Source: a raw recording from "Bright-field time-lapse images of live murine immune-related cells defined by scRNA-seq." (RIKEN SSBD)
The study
The depositors filmed single live mouse cells in bright field, then isolated each with an automated cell picker and profiled it by single-cell RNA sequencing, which gave its type. One set covers three cell lines (T cell, leukemia, hematopoietic progenitor), the other primary blood mononuclear cells.

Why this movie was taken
It is one recording of many, made so that label-free images of living cells could be paired with a sequencing-defined type; it was not chosen for any event. It is centred on one cell typed as the T cell line; the three lines were apparently imaged as a mixture (inferred from the file name). Nikon Ti2-E, 20x objective, transmitted light, one focal plane. There is no reporter: grey levels are optical contrast and depend on focus. 30 frames, 1 min apart, 0 to 29 min. The field is 32 x 32 µm, enlarged 4x from 100 x 100 pixels (0.08 µm per pixel as shown), with fixed contrast and no averaging. The crop appears re-centred on the cell in each frame, so travel across the dish cannot be read. No treatment or control is recorded; medium, temperature and substrate are unknown.

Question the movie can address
What do the outline, size, surface and internal texture of this cell look like over 29 min, and do they change?

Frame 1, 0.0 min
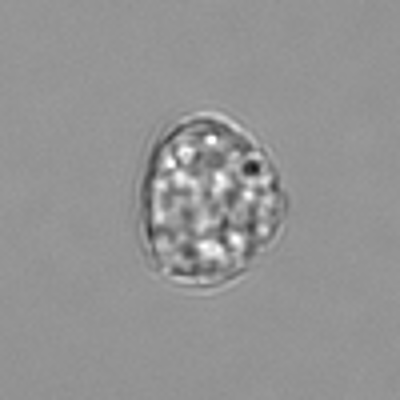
A cultured mouse T cell keeps its shape through a contest between its actin-myosin cortex, which tenses the membrane, and internal pressure, which pushes outward. Where the cortex weakens or detaches, membrane can bulge as a bleb; where actin polymerises against it, a ruffle or lamellipodium can form. Beneath the cortex lie a large nucleus and a thin rim of cytoplasm with mitochondria, lysosomes, vesicles and sometimes lipid droplets. Without a reporter, contrast comes from refractive index and focus, so the movie can test how stable the outline and texture are over 29 min, but not which molecules act.

At the start the cell has an intact, sharply bounded surface and measures about 11 by 14 µm, plausible for a cycling lymphoid line and larger than a typical resting T cell. It is slightly elongated rather than spherical, and one flank carries a low, broad bulge, which could be a shallow bleb, a small protrusion or a fold. There is no long uropod or spread lamella, so it is not clearly polarised for migration. The interior is coarsely granular, and no nuclear boundary can be traced. One compact, roughly 1 µm body near the bulging side is probably a lipid droplet, dense granule or vacuole, and may serve as a landmark for internal movement.

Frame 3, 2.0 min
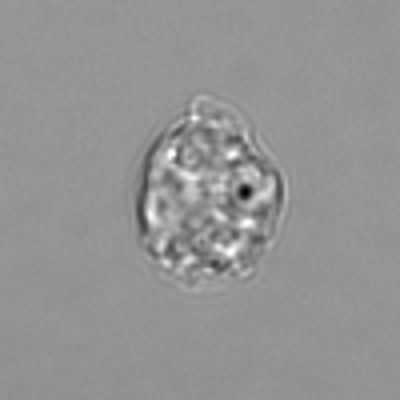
The T cell is actively remodelling its surface, deforming within a minute and changing again in the next. By 1 min the flank beside the dense body has flattened and the outline has become angular, with a small tag at the opposite lower edge. By 2 min a pale, granule-poor protrusion, roughly 1.5 µm high, caps the upper pole, and the lower margin has broken into small irregular knobs. Exclusion of granules fits either a bleb, where pressure lifts membrane off the cortex, or a thin actin-driven ruffle; one-minute sampling cannot separate them. Activity at both ends argues against a settled front-rear axis.

The dense body now lies about 3 µm inside the nearest flank, against about 1.5 µm at the start. Cytoplasmic flow, transport or rolling of the whole cell could each do this. The surrounding texture is also rearranged, but a focus shift probably contributes, so it is not firm evidence of organelle movement.

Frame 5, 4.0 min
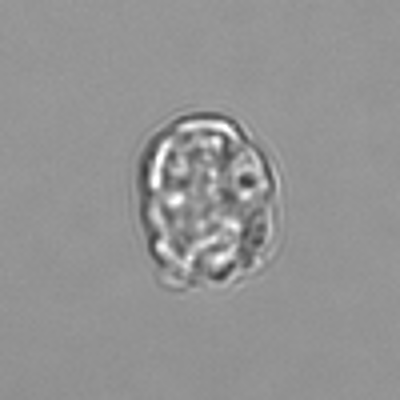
The T cell is withdrawing some surface protrusions while forming others, so cortical remodelling moves around the cell. The granule-poor cap at the upper pole is gone by 3 min, leaving a smooth pole, while a rounded bulge swells at the opposite end. By 4 min that bulge has given way to two unequal lobes with a cleft between them. The cap lasted less than 2 min, which fits a bleb whose cortex reforms and contracts: in primary T cells made to bleb by partial Arp3 loss, blebs expand in about 19 s and retract in about 32 s [PMC7028084]. A folding ruffle could be as brief. The cell does not shorten when the cap goes. At 3 min the new bulge makes it longer and narrower, about 15 by 10.5 µm, and it returns to about 14 by 11 µm only as the bulge is drawn in. Cytoplasm is therefore probably being shifted between the poles, with no sign of swelling or collapse.

The dense body now lies about 2 µm from its flank. Its shifting distance may reflect the flank moving in and out as much as internal transport, which weakens the earlier reading. It has also blurred, so the broad bright band inside the upper margin is probably a focus effect, not a thickened cortex.

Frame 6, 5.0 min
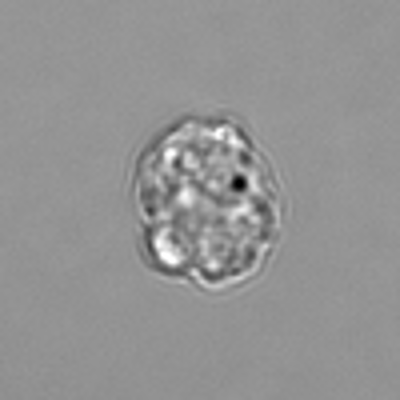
The T cell is drawing in its lower protrusions while the body widens, so remodelling continues without net growth. The smaller lobe at the lower pole has pulled back by roughly 1 µm, and the other has broadened, leaving a shallow notch in place of the deeper cleft. Length falls slightly to just under 14 µm while width rises from about 11 to nearly 12 µm. Cortical contraction pushing cytoplasm sideways could do this, but a slight roll of the cell would look similar. The upper pole has turned from smooth to faintly angular, so the surface there is not resting either.

The dense body has sharpened into a round spot about 1 µm across, roughly 2.5 µm from its flank, so it persists as a discrete structure. As it sharpened, the broad band under the upper margin disappeared, supporting a focus effect. Whether the body moved in depth or the focal plane shifted is unclear, and the rearranged granules carry the same doubt.

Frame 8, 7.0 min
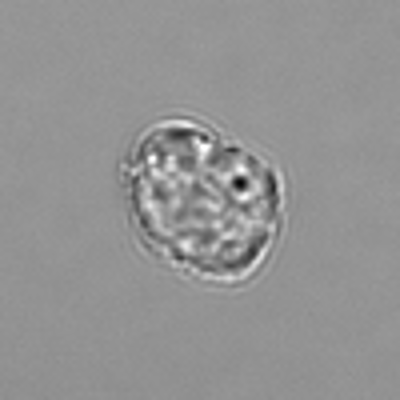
The T cell is still moving its surface activity around, closing one cleft and opening another. By 6 min the notch at the lower pole has filled, pale granule-poor margins border both poles, and the flank beside the dense body bulges outward. Local cortical weakening followed by repair could do this, though ruffling remains possible. A shallow indentation above that flank becomes a distinct cleft by 7 min, separating a smooth upper lobe from the shoulder holding the dense body. The cell is now elongated obliquely, about 14 by 10.5 µm, so its axis has tilted without clear growth. The cleft is one-sided, and nothing here suggests a division furrow.

A ragged tag about 1 µm long appears on the opposite flank at 7 min, probably a thin protrusion or fold, although attached debris could look similar.

The dense body lies roughly 3 µm from its flank, having kept nearly the same position while the nearby membrane bulged. That favours surface movement over transport of the body.

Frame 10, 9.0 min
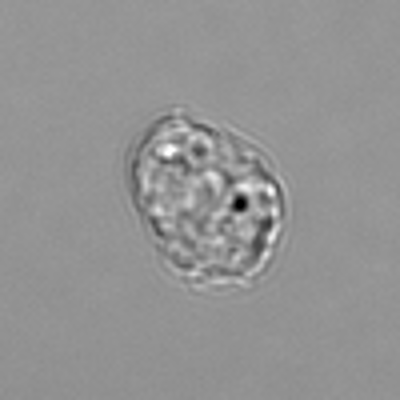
The T cell closes the 7 min cleft and raises new thin margins elsewhere, confirming that the indentation was a transient surface fold rather than a furrow. By 8 min the cleft is nearly smooth and the ragged tag has gone, so retraction or folding back now looks likelier than attached debris, though detachment remains possible. By 9 min a pale, granule-poor veil spans the former cleft, and another strip, about 1 µm deep and 4 to 5 µm wide, borders the lower pole. Their thin, sheet-like form probably favours actin-driven ruffles over round blebs, but shallow blebs are not excluded.

The dense body shifts about 1.5 to 2 µm toward the lower pole over two minutes, yet stays roughly 3 µm from its flank. The long axis becomes steeper by only about 10°, which at the body's distance from the cell centre would carry it roughly 0.5 µm. In-plane turning therefore explains about a third of the shift, and internal flow, or rolling out of the plane, probably supplies the rest. A fainter round body near the upper pole, visible at 8 and 9 min, is probably another vesicle or droplet coming into focus.

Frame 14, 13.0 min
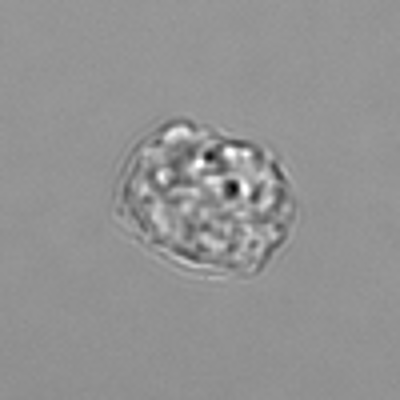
The T cell sustains protrusion at one site for several minutes, longer than its earlier transient folds. A small tag at the upper pole persists from 9 to 11 min and becomes a ragged projection about 2 µm long at 12 min. By 13 min a smooth, pale bulge about 3 µm wide replaces it. The ragged form suggests an actin-supported ruffle or fold, and the rounded form could be a bleb or the same fold retracting. Meanwhile the veil and lower strip disappear by 10 min, leaving a smooth, elongated cell of about 15 by 10.5 µm with a shallow opposite indentation. It then shortens and broadens to about 14 by 11 µm, gaining an angular lower corner without clear growth, and its long axis swings by about 40° between 10 and 13 min.

The dense body and what is probably the same second vesicle or droplet move from about 5.5 to 3 µm apart, but the line between them points the same way at 13 min as at 10 min. A rigid turn would do the opposite, rotating the line and preserving the spacing. The outline has therefore probably been remade around contents that moved separately, by internal rearrangement or out-of-plane rolling. Both bodies remain discrete, but focus changes still obscure the surrounding granules.

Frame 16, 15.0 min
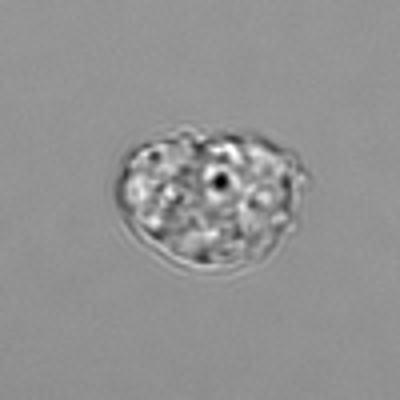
The T cell resorbs the upper bulge within a minute and draws in its angular lower corner, showing again that these shapes are temporary. By 14 min a thin pale strip lies along the upper margin, closer to the dense body than the bulge was, so it is probably a new veil and not the bulge's remnant. By 15 min that strip has given way to a knob about 1 µm across beside a shallow notch, while small tags appear on the flank to one side. Retraction by a reforming cortex could explain the lost bulge. The cell becomes a smoother oval of about 14.5 by 11 µm, close to its dimensions at 13 min, so the main change is in the surface and in direction: the long axis turns by a further 25° or so, ending nearly at right angles to where it lay at the start.

The dense body remains discrete, but the probable second body now lies about 5.5 µm away, up from about 3 µm. If it is the same one, their approach has reversed, fitting rolling or back-and-forth internal movement better than steady convergence. The line between them also turns by about 30° in the same sense as the outline, so some turning of the whole cell probably contributes this time.

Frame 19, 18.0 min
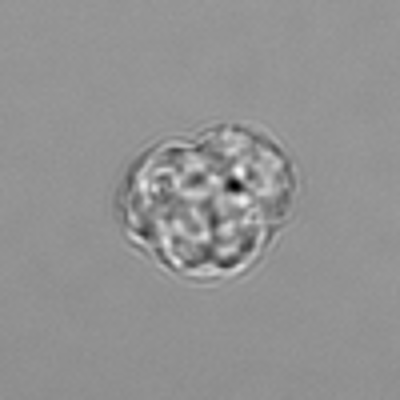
The T cell shifts from small, brief tags to broad lobes, suggesting that its cortex is now tensing unevenly over larger stretches of surface. By 16 min the upper knob and most of the side tags are gone, and shallow indentations on the upper and lower margins mark off one end. A granule-containing shoulder swells beside the upper indentation at 17 min, and by 18 min three rounded lobes meet at clefts. Local contraction bands squeezing cytoplasm into weaker regions could do this, though folding or overlap of lobes at different depths is possible. Three unequally spaced clefts argue against a single division furrow. The cell becomes rounder, about 13.5 by 12 µm, without clear volume change.

The dense body and probable second body stay 5 to 6 µm apart through 17 min, so the outline can change without much rearrangement of these landmarks. At 18 min the second body can no longer be identified confidently among the altered texture; rolling, internal flow or focus could explain this.

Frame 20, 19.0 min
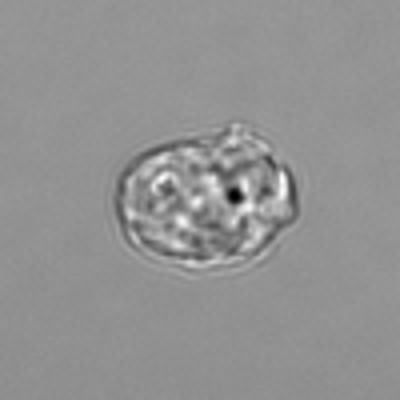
The T cell releases most of its lobed shape within a minute, so the 18 min clefts were temporary folds or contraction bands and not a division furrow. The two lobes away from the dense body merge into one smooth contour, while activity concentrates at the end nearest it. There the broad upper lobe has shrunk to an uneven shoulder with a ragged tag about 1 µm high, and a paler cap about 4 to 5 µm wide projects roughly 1 µm beyond a step in the outline. Local cortical weakness could produce the cap as a shallow bleb, and the tag may be membrane folding as the lobe retracts; actin-driven ruffling remains possible for both.

The cell is now about 14.5 by 10.5 µm without its tag, longer and narrower, which fits redistribution of cytoplasm or rolling. The dense body moves less than 1 µm and sharpens. A ring-like structure about 5.5 µm from it might be the second body, but changing focus prevents a firm match.

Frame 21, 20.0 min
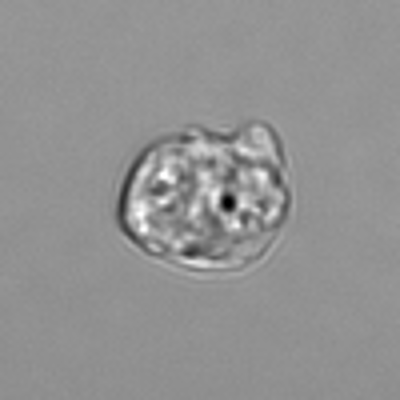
The T cell withdraws one protrusion and inflates another within a minute, all at the end nearest the dense body, so this region remains its most active surface. The pale cap has gone, leaving a rounded, granular end. Where the ragged tag stood, a smooth, granule-poor bulge about 3 to 3.5 µm wide now rises roughly 1 µm above a neighbouring notch. A dark line crosses its base, continuing the contour of the cell body. In a bleb, that could be cortex left behind as membrane lifts away; an overlapping fold could look the same. A thin pale margin also borders the lower flank near this end, probably a shallow bleb or veil.

The body shortens to about 14 µm and deepens to about 11 µm, so cytoplasm has probably shifted without net growth. The dense body moves less than 1 µm and stays about 5.5 µm from what is probably the same ring-like structure, so the interior is steadier than the surface.

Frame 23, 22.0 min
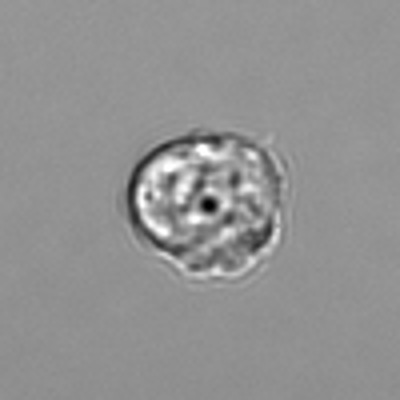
The T cell resorbs its upper bulge within a minute and then rounds up, while surface activity moves to the lower margin. By 21 min only a small pale remnant marks the bulge. That speed fits a bleb pulled in by its reforming cortex, but a collapsing fold is not excluded. A thin strip then lies along the lower margin, probably a veil or flap seen edge-on. By 22 min a granular lobe about 6 to 7 µm wide, with a scalloped rim, occupies that side. Cytoplasm has probably entered it, or an overlapping part of the cell has come into view.

The body shortens from about 14 to 12.5 µm and is now about 11.5 µm deep, so contraction or rolling could account for the rounding without volume loss. The dense body becomes nearly central, mostly between 21 and 22 min, partly because the far end draws in. The second body remains about 5.5 µm away at 21 min but cannot be matched securely at 22 min, when texture and edge contrast change, probably partly through focus.

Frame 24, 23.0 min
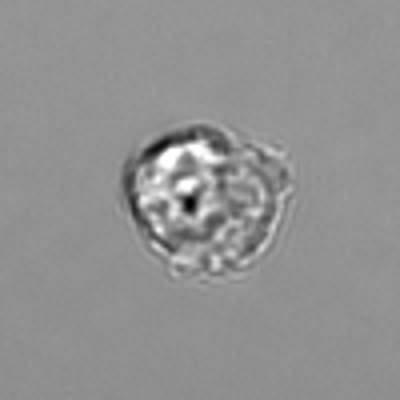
The T cell pushes out a new thin flap within a minute while its lower lobe breaks up into small knobs, so surface activity now occupies two sites. The flap, about 5 µm wide and projecting roughly 2 µm, extends beyond a curved line that continues the cell body's contour, with a notch separating it from a smooth upper dome. Its angular, uneven rim probably favours an actin-supported ruffle or fold over a simple rounded bleb, though a bleb crumpling as its cortex contracts could look similar. The lower lobe loses its continuous scalloped rim, consistent with partial retraction or folding.

The dense body moves about 1 µm closer to the smooth flank opposite the flap and looks elongated beside a new bright patch. Contrast is now strong on its side of the cell and weak toward the flap, so tilt, rolling or uneven focus probably contributes. The body, about 12 µm across without the flap, shows no clear growth, and no paired constriction suggests division.

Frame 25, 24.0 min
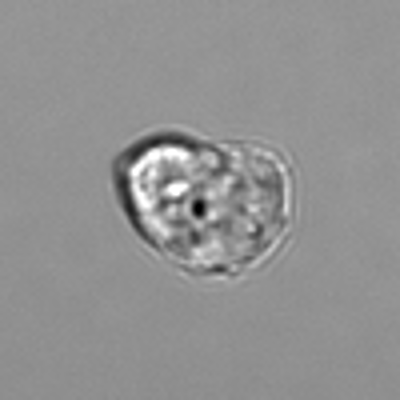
The T cell replaces its thin flap with a broad, granule-filled lobe within a minute, so cytoplasm has probably flowed into that side or the body has rolled to bring it into view. The flap's angular rim is gone and a smooth, rounded contour takes its place. A shallow indentation on the upper margin still separates the lobe from the dome, and a short curved line runs inward from it, as a fold or overlap of the two parts would. The lower knobs have also largely flattened, probably by retraction, while the dome's outer flank has become angular.

The cell lengthens from about 13 to 14.5 µm and narrows from about 12 to 11 µm, so its outlined area rises by only a few per cent, within the scatter of the recording. Redistribution of cytoplasm, spreading or tilting would explain this, and no volume increase is shown. The indentation is one-sided, unlike a division furrow.

The dense body moves less than 1 µm, becomes rounder again and separates slightly from the neighbouring bright patch. Its earlier elongation was therefore probably overlap or focus. Strong contrast persists around the dome, so the two halves may still lie at different depths.

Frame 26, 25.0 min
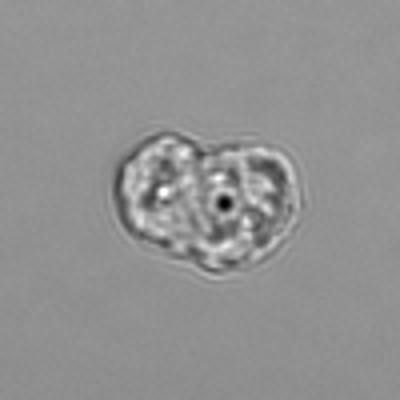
The T cell now shares its contents more evenly between its two ends, as cytoplasm probably shifts into the granular lobe that formed at 24 min. The dense body moves about 2 µm toward that lobe, passing the level of the upper cleft, so re-centring alone cannot explain the shift. What is probably the same bright patch in the dome, now a compact spot, shifts about 1 µm the other way, and the gap between the two doubles from about 2.5 to 5 µm. Turning in the plane cannot separate them, so either the contents are flowing toward opposite ends or the cell has rolled and shows the pair from a new side.

The cleft sharpens and a shallower indentation now lies roughly opposite, giving a broad waist about 9 µm across, only about 1 µm narrower than the lobe and barely narrower than the dome. This two-sided narrowing could be a contractile band, or a fold between overlapping parts. It is more symmetrical than before, but it is shallow, no chromosomes are visible and earlier clefts were brief, so division is not shown.

The cell is about 15 µm long and slightly narrower, without clear growth. The strong edge contrast around the dome has faded, so the halves probably lie at more similar depths, and the changed texture is partly focus.

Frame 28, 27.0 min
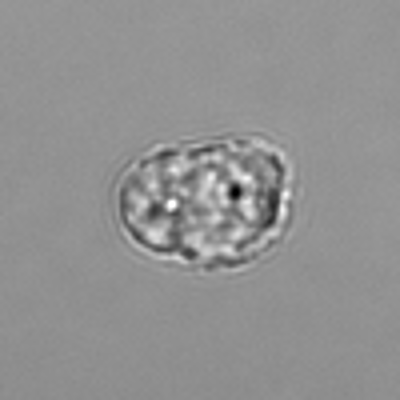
The T cell relaxes its waist within a minute, so the two-sided narrowing at 25 min was another temporary fold or contraction band, not a developing division furrow. By 26 min the dome has flattened, the upper cleft is a shallow dip, and the lower indentation has nearly gone. By 27 min the cell is a compact oval of about 14 by 10.5 µm, with only a small notch on the lower margin. A pale, granule-poor rim, roughly 1 µm deep, borders the granular lobe by 27 min, probably a shallow bleb or thin ruffle, though focus can exaggerate such an edge.

The dense body and a bright spot in the dome stay about 5 µm apart, while the line joining them turns by roughly 20°, mostly after 26 min. The outline tilts the same way, so the cell has probably turned in plane with little rearrangement between these landmarks. The dense body ends about 4.5 µm from the lobe's edge, against 6 µm before, partly because that end draws in.

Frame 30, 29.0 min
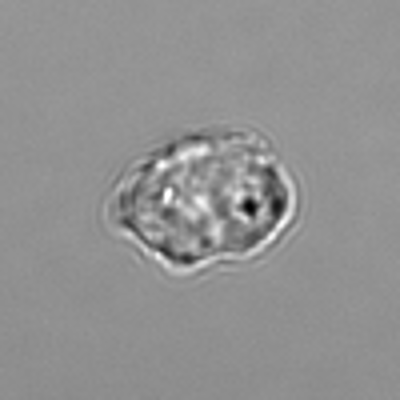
The T cell ends the recording still remodelling its cortex. By 28 min the lower notch has closed, and smooth, granule-poor lobes mark both ends, probably shallow blebs. By 29 min the lobe above the dense body has shrunk to a thin veil, while the opposite end has drawn into a blunt point with a slightly concave flank. A new shallow indentation on the lower margin is one-sided, so it does not suggest division.

The dense body and the dome's bright spot move from about 5.5 to 6.5 µm apart after 28 min, and their line swings by more than 20°, undoing the turn made after 26 min. The outline tilts back by only about 10°, so the cell has probably rocked back in part, while rolling or internal flow must add the rest, unlike at 25 to 27 min. The dense body is again well off centre, toward one end.

At about 14.5 by 11 µm, the cell closely matches its starting size. Over 29 min it stays intact, with no clear growth, collapse, division or lasting polarity, while its surface changes within minutes. The movie cannot identify the molecules driving this.

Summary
A T cell sets its shape by balancing actin-myosin tension in its cortex against internal pressure and actin-driven protrusion. This cell, sequencing-typed as the T cell line, stayed intact for 29 min while its surface changed almost every minute. Granule-poor caps, veils and small tags came and went at both poles and along the flanks from 1 to 13 min, most lasting 1 to 2 min. Its long axis also swung, in steps between 5 and 15 min, to nearly a right angle from where it began. The cell then formed broader, granule-filled lobes. Three lobes met at clefts at 18 min and largely merged by 19 min. A thin flap at 23 min gave way to a granular lobe at 24 min, and a shallow two-sided waist at 25 min relaxed by 27 min. Cortical weakening and repair, contraction and ruffling probably all contributed, but no molecule was visible. A dense body about 1 µm across persisted throughout. It lay near one flank at the start, close to the cell centre at 22 min and off centre again by 29 min, through turning, rolling or internal flow. The cell showed no clear growth, collapse or division, and no lasting polarity.

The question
The movie answers the question partly. The outline clearly changes: a compact oval with a low bulge at 0 min, cleft at 7 min, lobed at 18 min, flapped at 23 min, and blunt-pointed with a shallow indentation at 29 min. The surface alternates between smooth stretches and tags, veils or lobes. Projected size varies, about 12.5 to 15 µm long and 10.5 to 12 µm wide, while outlined area stays within about 6% of its mean, without a trend; volume cannot be measured. The interior stays granular, with one persistent dense body. Its finer texture also changes, but one focal plane cannot separate organelle movement from rolling or defocus, especially at 18 and 23 min.

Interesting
1. The cell protrudes repeatedly without settling on a front. It could be weakly adherent, unpolarised or stressed. Of three other cells of this line recorded the same way, two also reshape continually and one stays round and still, so restlessness alone is weak evidence of stress. In primary T cells, partial loss of Arp3 replaces lamellipodia with blebs [PMC7028084], so the two modes can trade off. I am confident of the changing protrusions, but not of their cause. Faster imaging with membrane and F-actin markers would separate blebs from ruffles; myosin or Arp2/3 inhibition, and a viability dye, would test mechanism and stress.

2. The cell forms clefts and a waist (18 and 25 min) that largely relax within 1 to 2 min. They could be transient contraction bands rather than furrows. The reversals are clear; contraction is moderately likely, with folding or overlap as alternatives. Myosin and chromatin reporters with z-stacks would test this.

3. The dense body persists, while its spacing from a probable second body or bright spot sometimes changes: from about 5.5 to 3 µm and back between 10 and 15 min, doubling from 24 to 25 min, and growing again from 28 to 29 min. From 25 to 27 min the spacing holds while the pair turns with the outline. This suggests spells of turning in the plane mixed with internal flow or rolling out of it. The dense body's persistence is fairly certain, but its identity and the second landmark's are not. Lipid-droplet and lysosome dyes with three-dimensional tracking would identify it and measure its motion.

